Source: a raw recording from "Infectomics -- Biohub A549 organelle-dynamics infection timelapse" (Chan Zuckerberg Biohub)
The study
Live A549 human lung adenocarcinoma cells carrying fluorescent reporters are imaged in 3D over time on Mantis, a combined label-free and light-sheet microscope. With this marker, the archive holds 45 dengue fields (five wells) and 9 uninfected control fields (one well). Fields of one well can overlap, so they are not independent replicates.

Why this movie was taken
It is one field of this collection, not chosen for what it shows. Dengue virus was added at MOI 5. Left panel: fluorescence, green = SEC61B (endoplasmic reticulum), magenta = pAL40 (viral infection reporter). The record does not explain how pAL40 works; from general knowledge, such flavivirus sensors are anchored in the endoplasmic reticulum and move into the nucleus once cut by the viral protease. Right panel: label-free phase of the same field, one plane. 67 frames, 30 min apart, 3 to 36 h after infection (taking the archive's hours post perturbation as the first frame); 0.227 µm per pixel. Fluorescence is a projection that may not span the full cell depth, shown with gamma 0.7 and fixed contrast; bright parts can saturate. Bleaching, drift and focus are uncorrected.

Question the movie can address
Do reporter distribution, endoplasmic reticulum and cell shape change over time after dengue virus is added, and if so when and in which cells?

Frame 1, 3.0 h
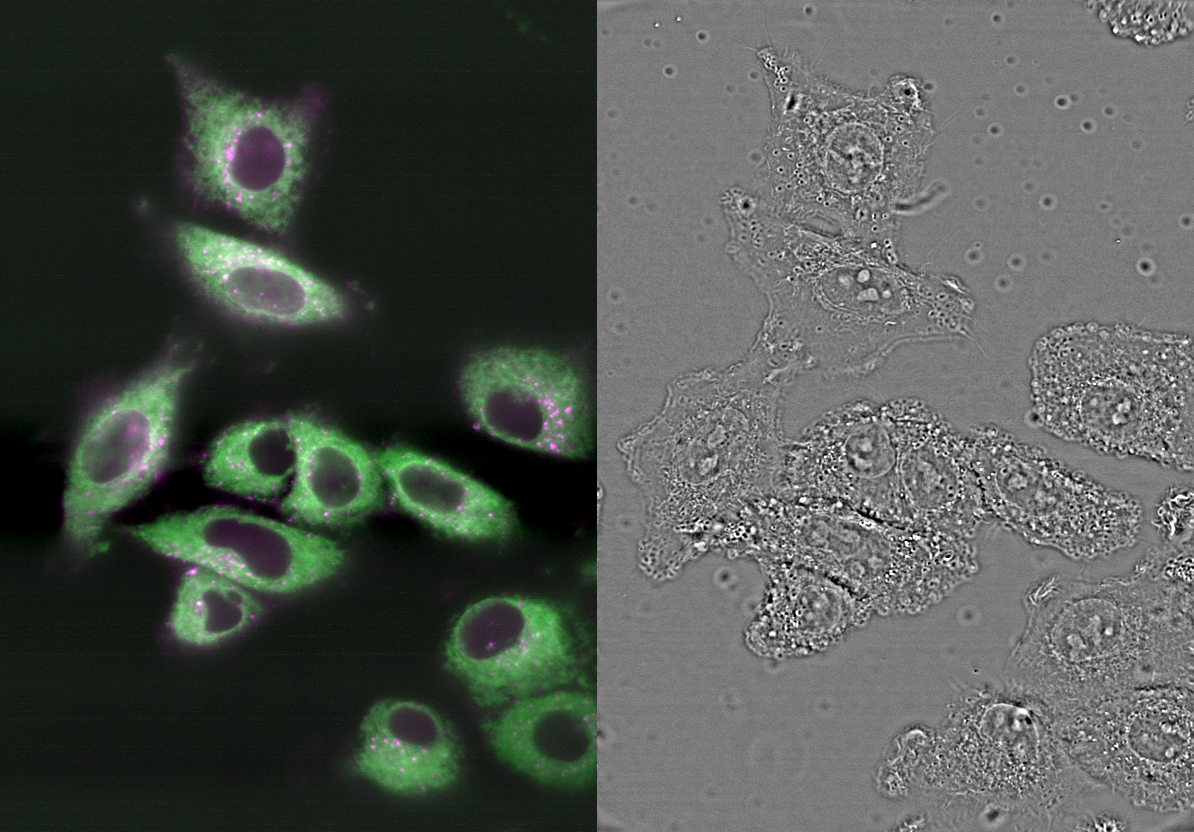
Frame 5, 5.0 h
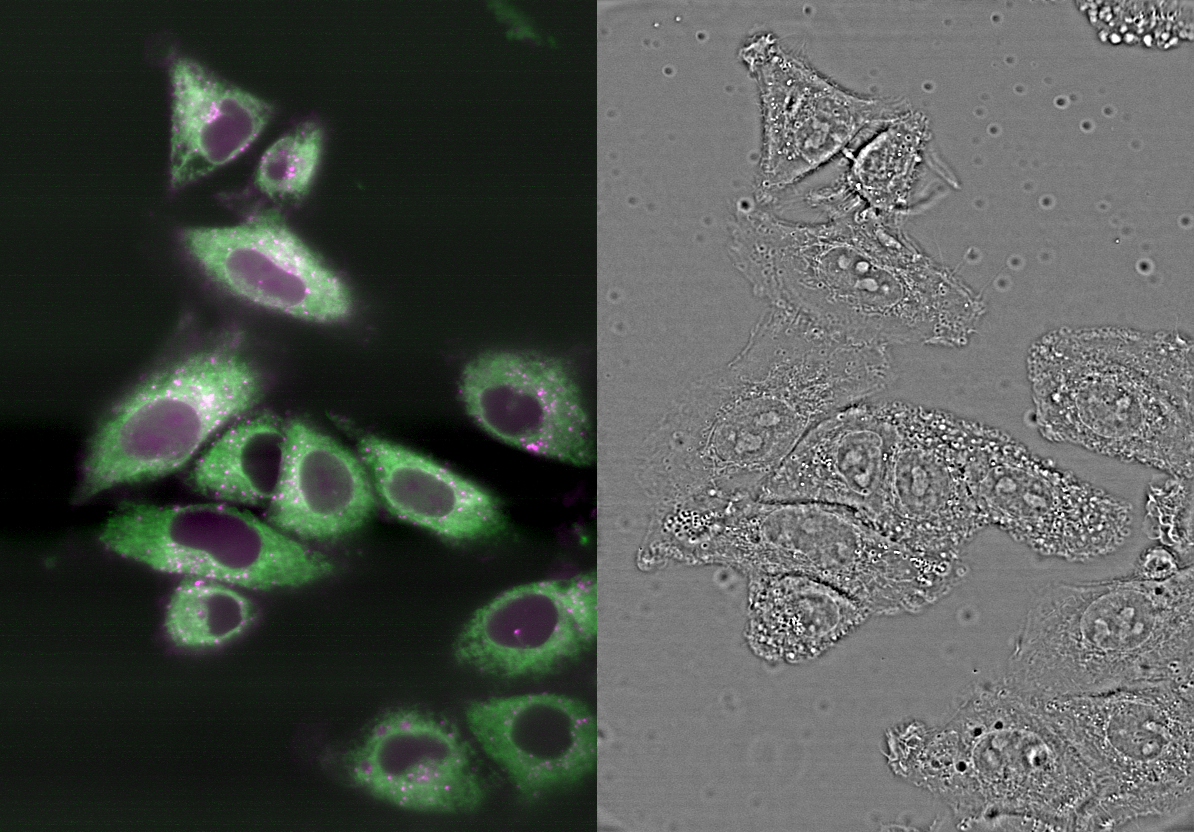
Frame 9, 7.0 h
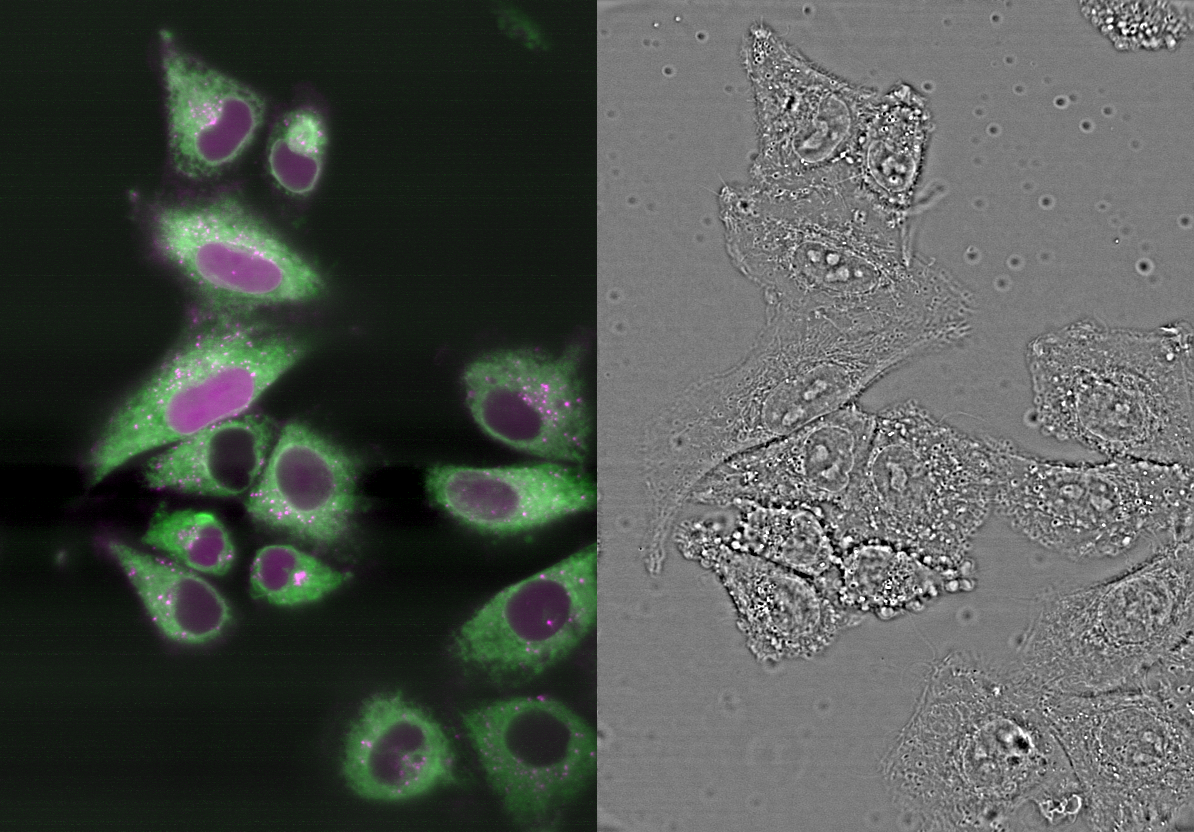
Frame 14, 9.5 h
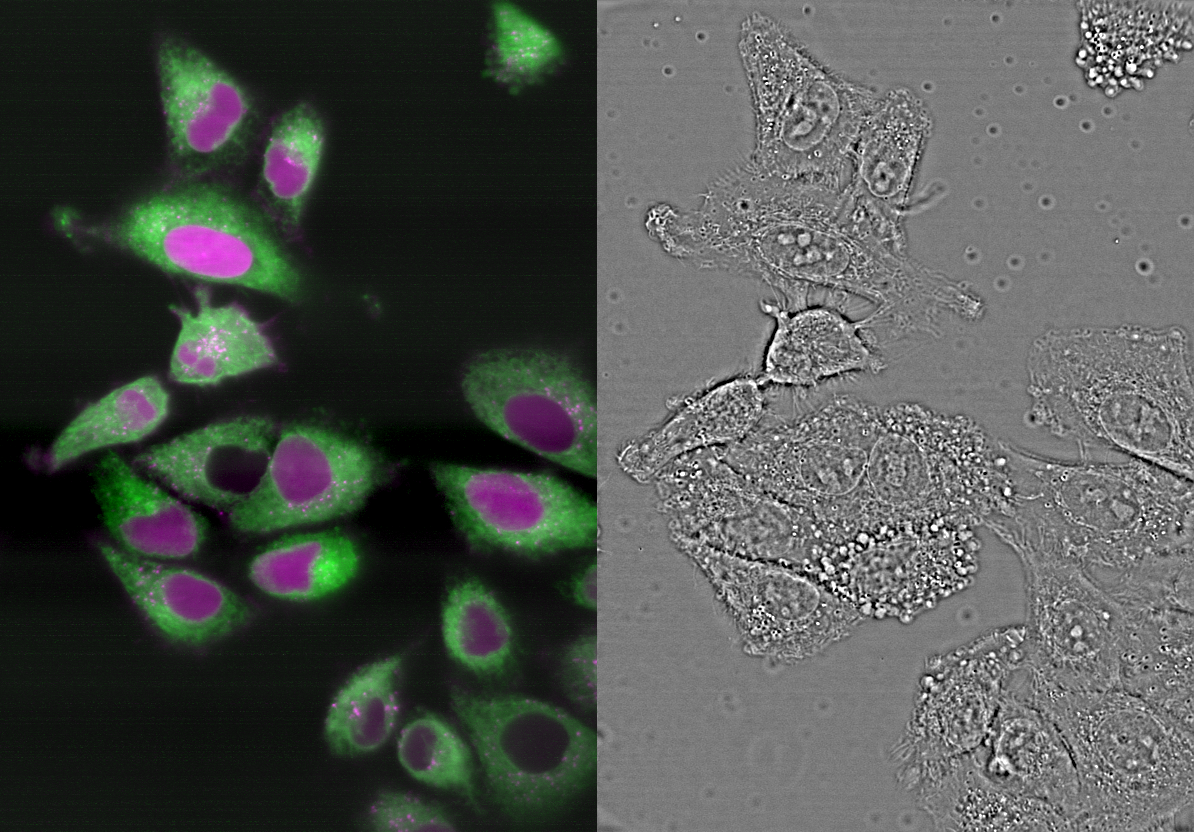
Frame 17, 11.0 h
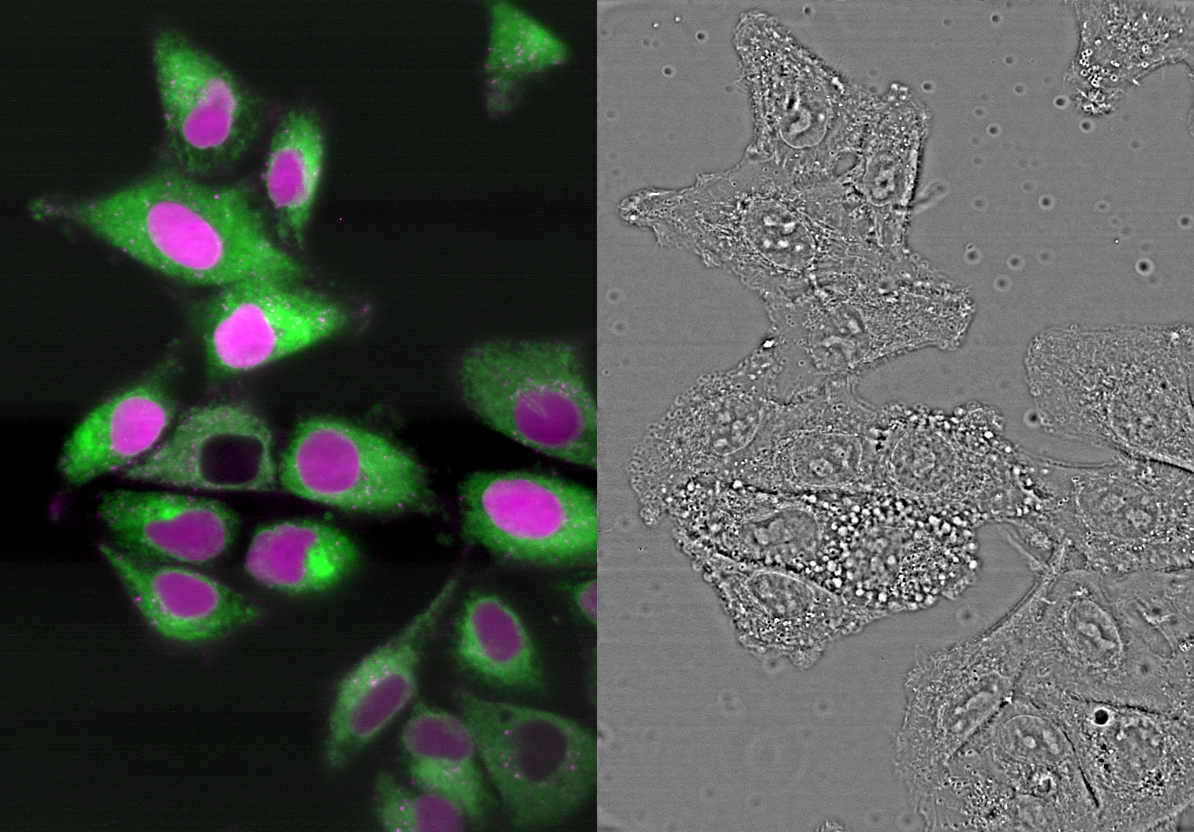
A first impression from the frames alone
The first responders already carried the most pAL40 haze, so reporter dose may explain both early onset and early death. Seen: at 3.0 h, before any clear shift, the cytoplasm of these two cells already holds visibly more pAL40 haze than most neighbours. They are also the first nuclei to fill, and their lineages leave no survivors. Established: a sensor in more copies gives a detectable cut product sooner, and overexpressed membrane reporters can stress the ER. Inference: the notes link early onset and early death through viral dose, but starting reporter level could produce the same link. Cells with little haze may have the same protease onset and cross the visible threshold later. Light from thicker cells could also add haze.

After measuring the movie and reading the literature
Brighter sensor cells look infected sooner
In five dengue-treated fields, cells that started with more infection sensor passed a fixed brightness cut-off earlier, but pooled over fields this link vanished when each cell was compared with its own starting level, and no consistent link to cell death was seen.

What cannot be tested comes first: there is no measure of virus (NS3, RNA), so the cause of any early response is open, and only 5 of 45 dengue fields and 1 of 9 controls were measured.

Infected cells carry a sensor thought to sit on the endoplasmic reticulum and enter the nucleus once cut (general knowledge; the record does not say). The first reader noticed that the two earliest responders already had more sensor at 3 h and later died, and asked whether sensor amount explains both.

The difference is real. Of twelve cells tracked, the two responders rank first and third in cytoplasmic sensor (377 and 267, dimmest 88), without relevant saturation. Both pass a fixed nuclear brightness at 5.5 h, the others at 9 h or later or never, and neither leaves survivors. The projection can add haze from thicker cells to both nucleus and cytoplasm, and may produce part of this.

Onset: over 57 tracked nuclei in five wells, brighter cells pass the fixed cut-off earlier in 5 of 5 fields (pooled rho -0.55, p=0.0005; 9.5 versus 12.0 h). Scored against each cell's own start, the pooled link is absent (0.03, p=0.85; 9.0 versus 9.2 h). Two further scores lean weakly towards bright cells being early (-0.26, p=0.056; -0.24, p=0.09). The pooled null hides disagreement: negative in B4 (-0.73) and A3 (-0.52), positive in B2 (+0.64) and B3 (+0.47), about zero in A4. After normalising, the upper cell falls to third at 8 h, near its neighbours; the left neighbour stays first at 6 h, so its early response is not explained by brightness alone. Normalising can itself over-correct. In the control 0 of 8 tracks passed the fixed cut-off; one poorly tracked nucleus tripped the normalised score.

Death: in the main field all 3 lineages with a seen death are among the six brightest, which fits the idea, although the second brightest left living daughters. In the three other fields followed, only 2 of 10 dead lines were brighter than their field's median, and the brightest line of each lived (judged by eye). Two bright uninfected cells did not bleb in the frames seen and one divided. A general link between sensor level and death is therefore not supported; too few deaths were seen to exclude a local one.

The record has no paper. The nearest opened paper, FlavER, already normalises nuclear reporter to ER signal and sees entry from about 8 h; the passages read do not relate starting level to onset or fate. What remains is practical: in these films, onset read by eye or by one threshold depends on starting brightness, so each cell should be scored against its own start.

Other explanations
1. Viral dose or cell state makes C truly early: C leads 3 of 5 scores, and normalised onset follows brightness in 2 of 5 fields. Against as a rule: opposite sign in 2 of 5 and about zero in 1; H, second after normalising, is in the dimmer half of its field. About 50% for cell C; no viral measure.
2. Overexpression kills. For: in the main field all 3 lineages with a seen death (B, C, I) are among the 6 brightest. Against: the other 3 bright ones (A, E, F) showed no complete loss; elsewhere 2 of 10 dead lines were above field median (A3 301, B2 308; below: B3 73-121 binucleate, 85, 142, 173; A3 156; B2 84, 165, 177), while the brightest lines in those fields (338, 351, 331) lived (by eye, no formal test). Control: 2 bright cells (208, 237) did not bleb in the frames seen; one divided. About 15%.
3. Thickness or out-of-focus haze in the projection. SEC61B also predicts fixed onset (-0.35, p=0.016) and half-maximum (-0.33, p=0.02); the pAL40/SEC61B ratio predicts fixed onset only weakly (-0.30, p=0.03). Likely contributes; about 35% as main factor.
4. Cleavage already begun at 3 h. Starting N/C of B and C (0.70, 0.73) is the highest in the field, but within other fields (to about 0.9) and the control (0.37-1.10). About 10%.

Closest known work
PMC9640912 (FlavER; opened, passages only): ER-anchored, protease-released nuclear reporter plus ER marker in dengue-infected U2OS cells; nuclear entry from about 8 h, no increase in mock; nuclear reporter is divided by ER signal in the nucleus to correct non-specific nuclear fluorescence. Same: sensor principle, similar timing, the need to normalise. Different: cell line and reporter; the passages read do not relate starting reporter level to onset or death. What is left as new is only that comparison, in A549 cells. Not opened, abstracts only: PMC5697845 (DENPADS), PMC11203561 (PLpro-ERNuc), PMC5094736 (HIV: multiple infections per cell give earlier onset, a lead for the dose rival).

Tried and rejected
Tracking without exclusive assignment made tracks jump; replaced. Left out: frame-leaving, swapped or unclear tracks, and two A4 cells mis-segmented at the start (N/C 1.6). Mean instead of median ring: same result. N/C=1 rejected as a main score because 3 of 8 control tracks trip it. Checks failed technically; redone for B3, A3 and B2 in a check. Some lines there were lost and not scored. Not done: fates in A4, the other 40 dengue and 8 control fields, viral staining.

